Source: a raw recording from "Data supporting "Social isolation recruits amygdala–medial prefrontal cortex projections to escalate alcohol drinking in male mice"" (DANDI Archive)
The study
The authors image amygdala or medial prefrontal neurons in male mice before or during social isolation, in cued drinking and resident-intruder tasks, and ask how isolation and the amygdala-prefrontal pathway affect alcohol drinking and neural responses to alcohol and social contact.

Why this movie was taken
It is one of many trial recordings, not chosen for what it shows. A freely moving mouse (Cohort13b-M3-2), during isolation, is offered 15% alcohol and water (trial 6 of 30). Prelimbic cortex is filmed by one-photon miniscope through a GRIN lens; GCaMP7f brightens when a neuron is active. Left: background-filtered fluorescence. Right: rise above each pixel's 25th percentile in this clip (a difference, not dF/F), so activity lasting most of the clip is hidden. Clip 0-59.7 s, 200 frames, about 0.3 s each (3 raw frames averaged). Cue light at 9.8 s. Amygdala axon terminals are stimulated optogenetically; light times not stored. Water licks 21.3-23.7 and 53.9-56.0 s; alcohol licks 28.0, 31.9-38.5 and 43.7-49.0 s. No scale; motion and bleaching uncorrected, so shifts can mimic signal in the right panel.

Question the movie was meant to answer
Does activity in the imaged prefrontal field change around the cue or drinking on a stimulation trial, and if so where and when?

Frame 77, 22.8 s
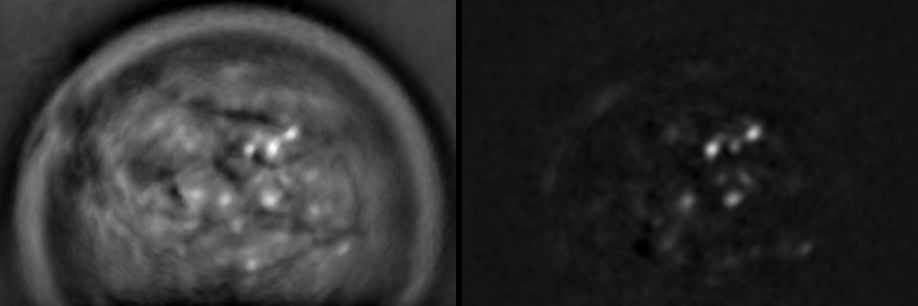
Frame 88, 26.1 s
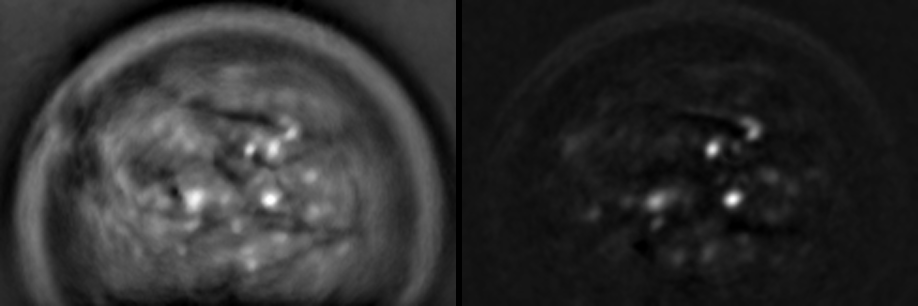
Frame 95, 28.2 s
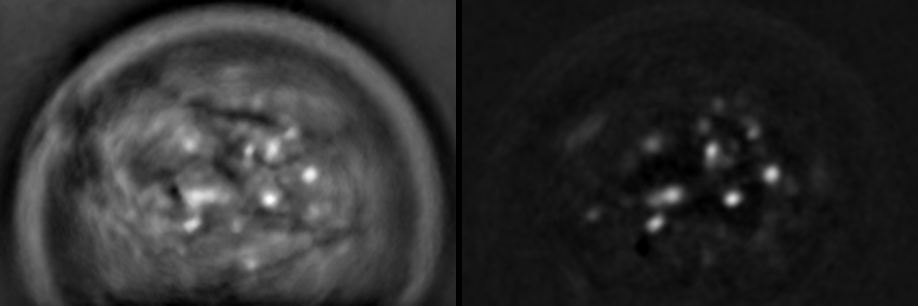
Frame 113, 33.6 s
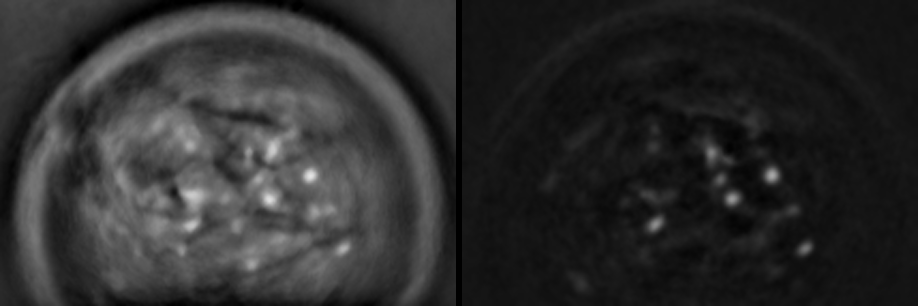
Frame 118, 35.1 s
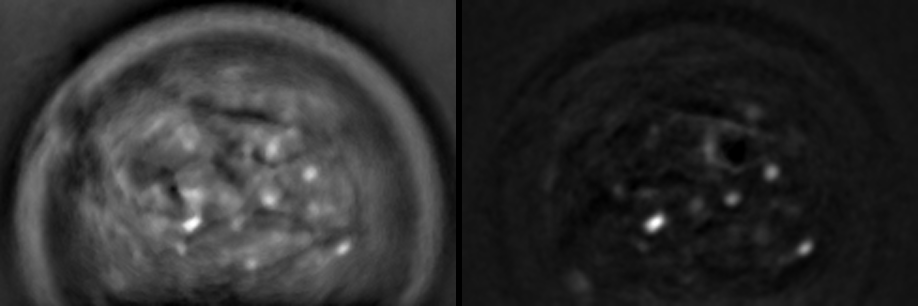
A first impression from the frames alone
One prelimbic neuron is raised through most of the drinking epoch and low before and after it. The notes treat this cell as a series of unrelated bouts, but the contact sheets suggest an envelope. Its site sits at or below its own baseline before drinking (a dark disc at about 4-18 s). It emerges near 21.6 s, just after the first lick at 21.3 s, and is visible in most sampled frames through both fluids and the pauses, with peaks near 26.7, 30, 42.6 and 49.8 s. It is nearly gone at 57.9 s and dark again at 59.4 s, after the last lick at 56.0 s. Inference: a slow engagement or drinking-state signal, carried across licks and fluids, with faster bursts on top. Bleaching cannot explain both the rise and the return. One trial with one start and one end could match by chance.

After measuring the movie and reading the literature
Slow-fading bursts can mimic a drinking-long signal
In one trial, one prefrontal neuron of an alcohol-drinking mouse stayed bright from just before the first lick until after the last, but a few separate bursts that each fade over several seconds can produce most or all of this, so it is not good evidence for a drinking state.

A neuron in the prelimbic field brightens as the mouse begins to drink and stays above its earlier level until after the last lick. The first reader suggested a slow drinking-state signal. The brightness is real in this one cell and one trial; the state is not shown. The test that would settle it, the same cell over the other 29 trials, could not be run.

The cell is a fixed compact soma. Corrected and raw traces coincide and its surround is flat. Its level rises from 34-38 to 91 between first and last lick, with every frame above 5 SD. However, the rise starts at 20.4-20.7 s, before the first lick at 21.3 s; the signal is still fading at the end; and the dark disc beforehand comes from the panel's percentile baseline.

The trace looks like a staircase: bursts at about 20.7, 22.2-23.1, 24.6-26.4, 29.1-29.7, 41.7 and 48.6-49.8 s, each followed by a smooth fall. With a decay of 5.6 s, bursts alone fit best and the fitted plateau is zero. That model's event times came from the trace itself, so it shows sufficiency only.

The evidence is not one-sided. If the decay is shorter, a plateau improves the fit, reaching 9 units at 4.5 s and 18 at 3.5 s against a peak near 115. The field's median decay is 3.7 s, at which drive during alcohol licks is small but above zero. The last decay is faster than the mid-epoch one, and each predicts the others only fairly (R2 0.80-0.85). Weak continuing drive therefore remains possible. Yet drive between bouts exceeds drive during alcohol licking at every decay tried, and a plateau free to slide fits best when it starts at 15.6-19.2 s, before drinking. Lick-frame drive is at chance.

The match to the epoch is uncommon for one cell (3 of 199 shifts), but about 0.24 are expected among 85 regions before counting choice of epoch. The main movie has a mild excess of such regions; five others show no clear one. At the mapped site in the same mouse before isolation, nothing rises with drinking, though focus may differ.

Why decay lasts seconds is untested. Published bouton decays for this indicator are far faster, so slow clearance or fading firing is likely. Stimulation runs from cue to bottle retraction and may shape activity, also untested. The source paper analyses bout-aligned responses only in the passages read. Prelimbic lick-bout neurons are known (PMC3622888); nothing established here goes beyond that.

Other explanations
1. Sustained drinking-state drive, at most a small part of the signal (about 15%). For: all frames raised; whole-epoch AUC 0.987, reached by 3 of 199 circular shifts and 0.28% of random-burst simulations; plateau preferred if the decay is 5 s or less. Against: about 0.24 such cells expected among 85 ROIs before post-hoc choice of epoch; rise before first lick; no step down at the last lick; best-fitting plateau starts before drinking; mapped site flat earlier.
2. Approach or between-bout bursts (about 20%; concerns burst timing and can coexist with either account). For: bursts at 20.7, 24.6-26.4, 29.1-29.7 and 41.7 s lie outside lick bouts. Against: bursts also in the water bout and at the end of the alcohol bout; six bursts, one trial, shift test at chance.
3. Terminal stimulation as main cause (about 8%). Methods: light from cue onset to bottle retraction. Rise is about 11 s after cue, so not a direct onset response; slow facilitation untested, light times not stored.
4. Fading persistent firing rather than slow calcium (about 15%, a version of the best explanation or of rival 1). Not separable here.
5. Motion, focus, neuropil or bleaching (under 3%): traces coincide, ring flat.
Percentages overlap where stated and do not sum to 100.

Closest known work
Nearest opened: PMC3622888, rat prelimbic spikes; about 30% of neurons modulated by lick bouts, 25.3% at bout onset and 6.8% at offset, some rising or falling after bout start. Same region and behaviour; differs in spikes, many bouts, water reward and real bout locking, which this cell does not show. What is left as new: nothing established.
PMC13633117 (opened): same data, bout-aligned analysis only.
PMC6712204 (opened in part): mPFC firing separates drinking from non-drinking trials before alcohol is available; trial-level, not a plateau in one imaged cell.
PMC12045362 (opened in part): jGCaMP7f decays in 77-126 ms in granule-cell boutons, slowing with use; far faster than here.
PMC4760968 (abstract only): calcium traces are temporally smeared, the general principle.
PMC4375994 (abstract only): rostral prelimbic inactivation and licking; causal, not cell-level.

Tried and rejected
- First registration failed on an unsupported argument; redone in a check. A check was an empty test.
- Motion or neuropil: rejected.
- Decay fits that disagree: the middle transient gives 1.96 s in a free fit with its floor at 50.5, 5.3 s with fixed baseline; the last gives 4.3-5.5 s depending on start and baseline. Other cells range widely: 5.6-7.3 s for several, 13.7 and 21 s for two, so 5-6 s is not a constant of the field.
- Bursts-only model at shorter decays leaves residuals (5.3 in 31.9-38.5 s at 4.8 s; 2.8 at 5.3 s; 0.4 at 5.9 s).
- Field-wide envelope: main movie 12 of 85 ROIs with AUC > 0.8 against shift mean 5.5 (range 1-11), and 5 with AUC > 0.9 against 1.5, a mild excess that goes against a purely chance account. Other movies, observed/shift mean: 16/20.3 of 105, 11/8.0 of 61, 8/5.0 of 52, 7/14.9 of 73, 2/5.6 of 48. ROIs share slow decays and are not independent.
- Same cell before isolation: fields correlate 0.60 when aligned, 0.27 or less at six offsets; mapped site AUC 0.10, nearest active ROI 6.8 raw px away, AUC 0.25.
- Raw data processing: averaging 3 frames (0.3 s) and spatial filtering cannot create multi-second decays (inference). The 25th-percentile subtraction does create the dark disc, and one clip cut to one trial leaves a single start and end.

